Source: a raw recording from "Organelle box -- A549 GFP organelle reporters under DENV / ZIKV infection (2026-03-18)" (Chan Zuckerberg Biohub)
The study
Live A549 human lung adenocarcinoma cells, each well carrying one GFP-tagged organelle marker, were imaged in 3D every 6 h on a spinning-disk confocal, in two uninfected wells, one dengue-infected well and one Zika-infected well per marker.

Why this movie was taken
It is one of 9 fields from dengue well C6 for this marker, collected to compare organelles across conditions; it was not chosen for what it shows. Left: GFP-tagged RAB11A, a marker for recycling endosomes. Right: the same field in label-free phase (reconstructed from brightfield), one plane. Four frames at 0, 6, 12 and 18 h after the first frame; filming began a few hours after virus was added, and the dose is not given. 0.353 µm per pixel. GFP is a maximum projection that may not span the whole cell depth, shown at gamma 0.7 with fixed contrast; the brightest parts can saturate. No channel reports which cells are infected. Cells can move, divide or detach unseen between frames. Bleaching, drift and focus are uncorrected. Fields of one well may overlap and are not independent replicates.

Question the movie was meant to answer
Do the RAB11A signal and the cells' appearance change over 18 h in a dengue-infected well, and does any change differ from uninfected wells?

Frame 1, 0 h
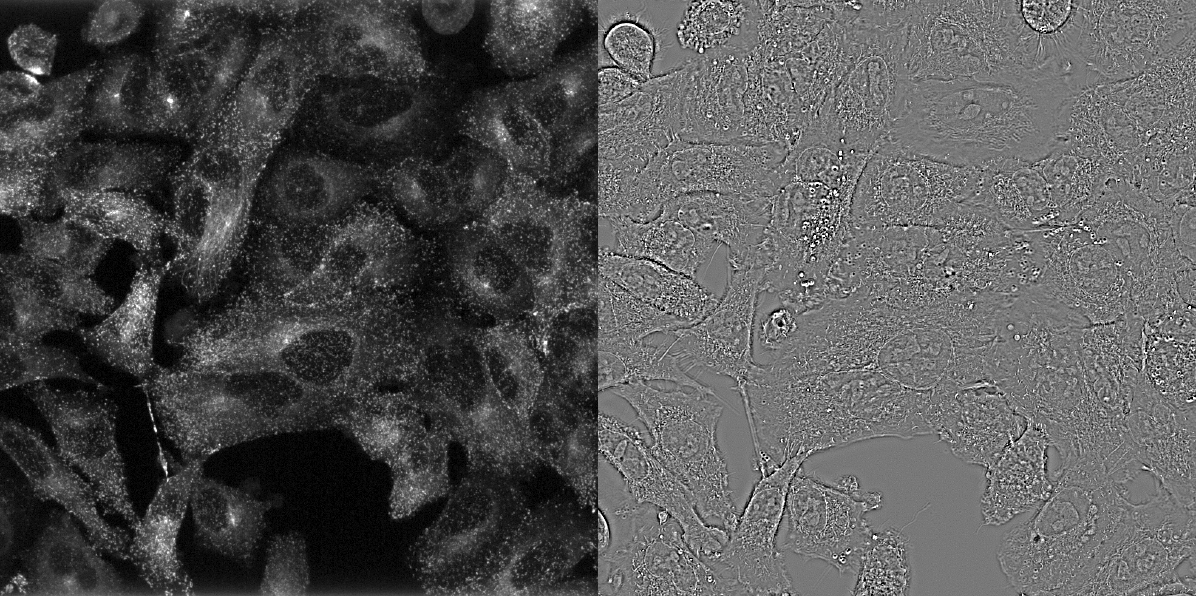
Each A549 cell here runs a recycling circuit. RAB11A, a small GTPase, sits on endosomes that collect internalised receptors and adhesion proteins, and its GTP-bound form recruits effectors and motors that carry this cargo along microtubules and actin back to the plasma membrane. Dengue enters by endocytosis but replicates on ER membranes and leaves through the secretory pathway, so any effect on recycling endosomes could be indirect. The experiment asks whether this compartment shifts as infection proceeds.

A few hours after virus addition, most cells are spread and attached in a nearly continuous sheet, with gaps over about 5% of the field. RAB11A marks small vesicles scattered to the cell edges, over a diffuse haze that probably includes cytosolic GFP-RAB11A. Several cells also gather it into a bright spot beside the nucleus, as expected of a pericentrosomal recycling compartment. In one elongated cell, packed with 1–2 µm granules that could be vacuoles or lipid droplets, the signal follows fine filaments, probably microtubule tracks. Dots over the nuclei probably lie above or below them in the projection. RAB11A also beads a thin process, about 35 µm long, linking two cells, either a trailing tail or a leftover division bridge. Signal differs widely between neighbours, which could simply be expression level. A few rounded or thick granular cells, two of them with radiating fibres, may be dividing or detaching. Nothing here identifies infected cells.

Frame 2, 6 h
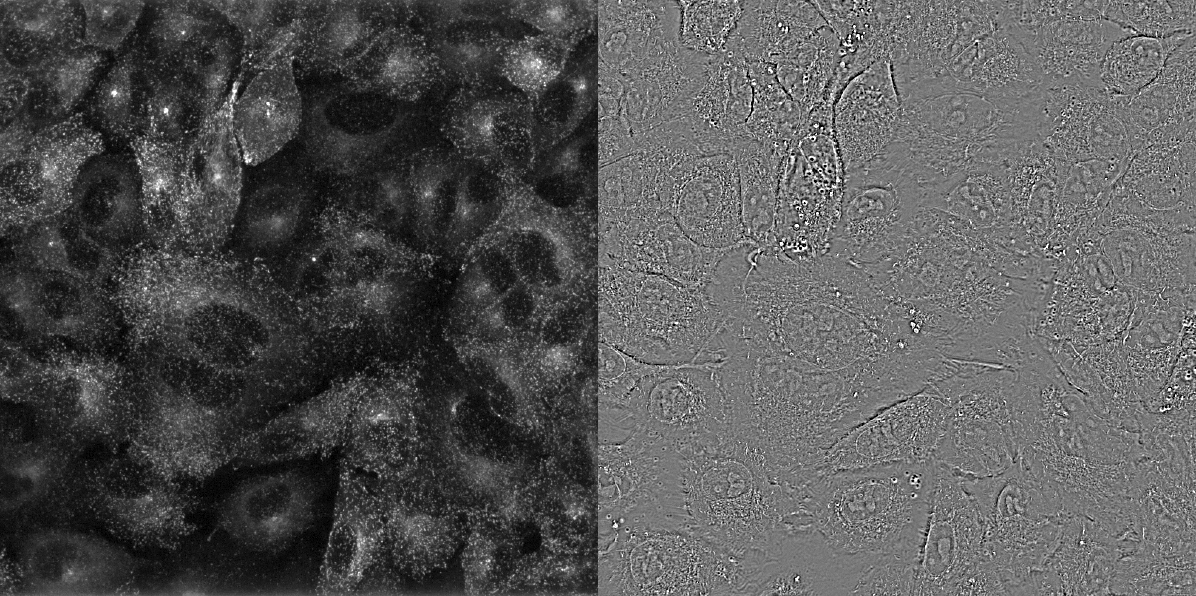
The A549 sheet has closed its gaps, while its recycling compartment keeps much the same layout. Thin, spread cells now cover practically all the substrate that was bare at 0 h, and a pair of adjoining nuclei, probably in one large cell or two closely joined ones, has shifted about 25–35 µm toward a former gap. A dim cell near the top moved only a few micrometres, so this is migration and not stage drift. Spreading cells need adhesion proteins and membrane delivered to their edges. In A549 cells, loss of the RAB11 effector RCP slows migration and N-cadherin recycling [PMC5739595], though delivery itself is not visible here.

RAB11A still marks scattered vesicles, with juxtanuclear spots in several cells, and shows no sheet-wide clustering or loss. The thin process between two cells is gone, probably retracted or severed. The granule-filled elongated cell is narrower, without its earlier filaments, and RAB11A is bright along its border with a neighbour, perhaps from membrane overlap. The two rounded cells with radiating fibres are no longer evident; they may have respread, divided or detached. A thick granular cell at the top edge remains. None of this points specifically to dengue.

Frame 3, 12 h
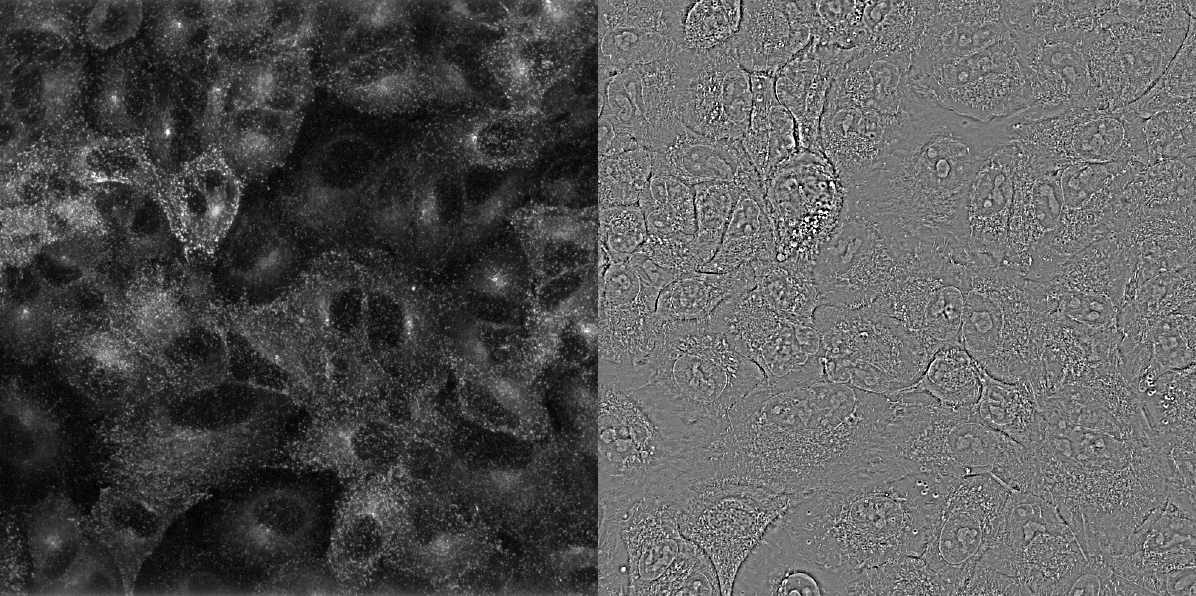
The A549 sheet keeps rearranging while most cells keep their recycling compartment as scattered RAB11A vesicles, often with a juxtanuclear spot. Smaller, crowded cells now pack the left side. Division, migration or both could explain this, since 6 h gaps hide the steps. A compact, high-contrast cell mid-sheet and a rounded one at the lower edge may be dividing or retracting.

The clearest change is in what is probably the same granule-filled cell, now shorter, rounder and apparently thicker. Its RAB11A vesicles look coarser and brighter along the edges, and its brightest vesicles are about twice as dense as at 6 h, while the rest of the sheet hardly changes. The dark areas they surround are far larger than the 1–2 µm granules, so they are probably nuclei or nuclear lobes. It retains a juxtanuclear spot, so its recycling centre has not obviously dispersed. Retraction would crowd vesicles into less area and brighten the projection, but endosome enlargement or stress is also possible. One such cell cannot be tied to dengue.

Dim regions beside it still contain spread cells in phase, so low GFP there mainly means low expression or signal, not empty space. There is no sheet-wide RAB11A collapse or cell loss.

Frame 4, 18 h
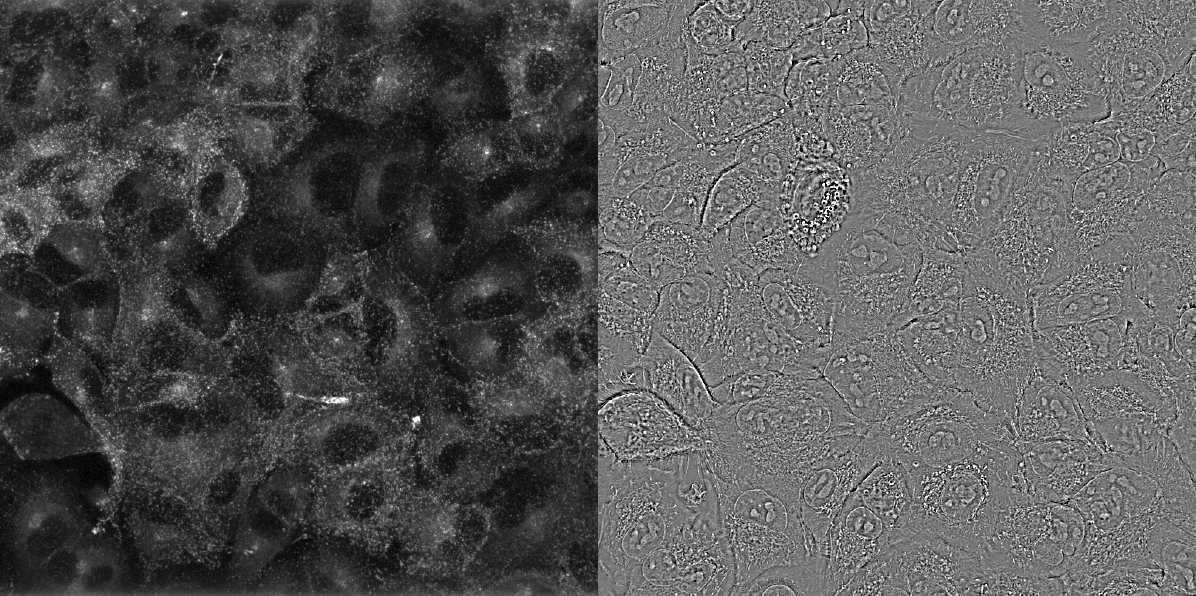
The A549 sheet, already continuous, is now more crowded, with roughly 60 nuclei in view against about 45 at the start, so any dengue infection present has not caused widespread loss or detachment by this time. RAB11A still marks scattered vesicles and juxtanuclear spots in several cells; the recycling compartment has neither collapsed nor clustered across the sheet.

The granule-filled cell is somewhat smaller but still attached. Its RAB11A is dimmer and finer than at 12 h, its brightest vesicles are back near their 6 h density, and its juxtanuclear spot is no longer clear, so the coarse, bright vesicles did not keep building up. At the left edge, another cell has thick, high-contrast borders, fibres along one side that look like retraction fibres, and mostly diffuse RAB11A with few vesicles. It is probably pulling in its edges, from rounding or stress, and part of it may lie outside the projected depth.

A new, intensely RAB11A-positive rod about 10 µm long, with a thin tail, lies mid-sheet, and a smaller, compact RAB11A-rich body sits at a nearby cell border. RAB11 vesicles enter the furrow and midbody of dividing cells [PMC3310825], but no clear daughter pair flanks the rod, so a retraction fibre or cell fragment is equally possible. Without infection labels, none of these local changes can be assigned to dengue.

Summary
RAB11A directs a return route in A549 cells: internalised receptors and adhesion proteins enter recycling endosomes, which motors carry along microtubules and actin back to the plasma membrane. At 0 h, RAB11A marked scattered vesicles, a diffuse haze and, in several cells, a juxtanuclear spot, the expected pericentrosomal pool. By 6 h, spread cells had covered practically all the bare substrate, and some had moved tens of micrometres. Recycling could have supported this spreading, but cargo delivery was not visible. At 12 and 18 h, the already continuous sheet grew more crowded, from roughly 45 nuclei at the start to about 60, through division, migration or both, and most cells kept the same vesicle layout.

Exceptions were local. A granule-filled cell narrowed by 6 h, rounded with coarse, bright RAB11A vesicles at 12 h, and had dimmer, finer ones at 18 h. Also at 18 h, an edge cell showed mostly diffuse RAB11A, and an intensely positive rod and a compact body appeared mid-sheet. The sheet did not visibly lose cells on a large scale.

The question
Between 0 and 18 h, the cells clearly changed: they closed gaps by 6 h and then crowded together. RAB11A changed strongly only in individual cells, most plainly the granule-filled cell at 12 h. Across all four frames, scattered vesicles and juxtanuclear spots persisted, without sheet-wide collapse or clustering. Mean RAB11A signal over cells stayed within about 5%, and the density of bright vesicles fell about 18%, a drop that bleaching, focus or cell turnover could cause.

No difference from uninfected wells is evident, though the comparison is small. Three uninfected fields from two wells also closed their gaps, and their bright vesicles fell by 19–27%. They also contained a vacuole- or droplet-filled cell, rounded cells with diffuse RAB11A, and intensely positive processes or compact bodies, so none of these is peculiar to dengue. Two other dengue fields lost 0 and 17% of bright-vesicle density. With few fields, one dengue well and infected cells unmarked, a subtle effect, or one limited to a minority of infected cells, cannot be ruled out.

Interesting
1. The granule-filled cell stayed attached as it shrank from about 830 µm² at 6 h to 600 µm² at 18 h, while its bright RAB11A vesicles doubled in density and then fell back. Stress could have enlarged its endosomes reversibly, or rounding could simply have crowded them in projection. Whether its granules are vacuoles or lipid droplets is also open. I am fairly sure of the shape change, unsure of the cause. Imaging every few minutes in full 3D, with lysosome, lipid and death dyes followed by dengue staining, would help.

2. The edge cell at 18 h had diffuse RAB11A and few vesicles. RAB11A may have left membranes, as can happen when a Rab is GDP-bound, or the vesicles may lie outside the projected depth of a retracting cell. I have low confidence in either. Full stacks, endogenous RAB11A staining and transferrin-recycling assays could separate them.

3. RAB11A concentrated in a beaded process at 0 h and a tailed rod at 18 h. These could be cytokinetic bridges, retraction fibres or fragments. The concentration is clear, the identity is not. Frequent imaging with tubulin and midbody markers would test this.

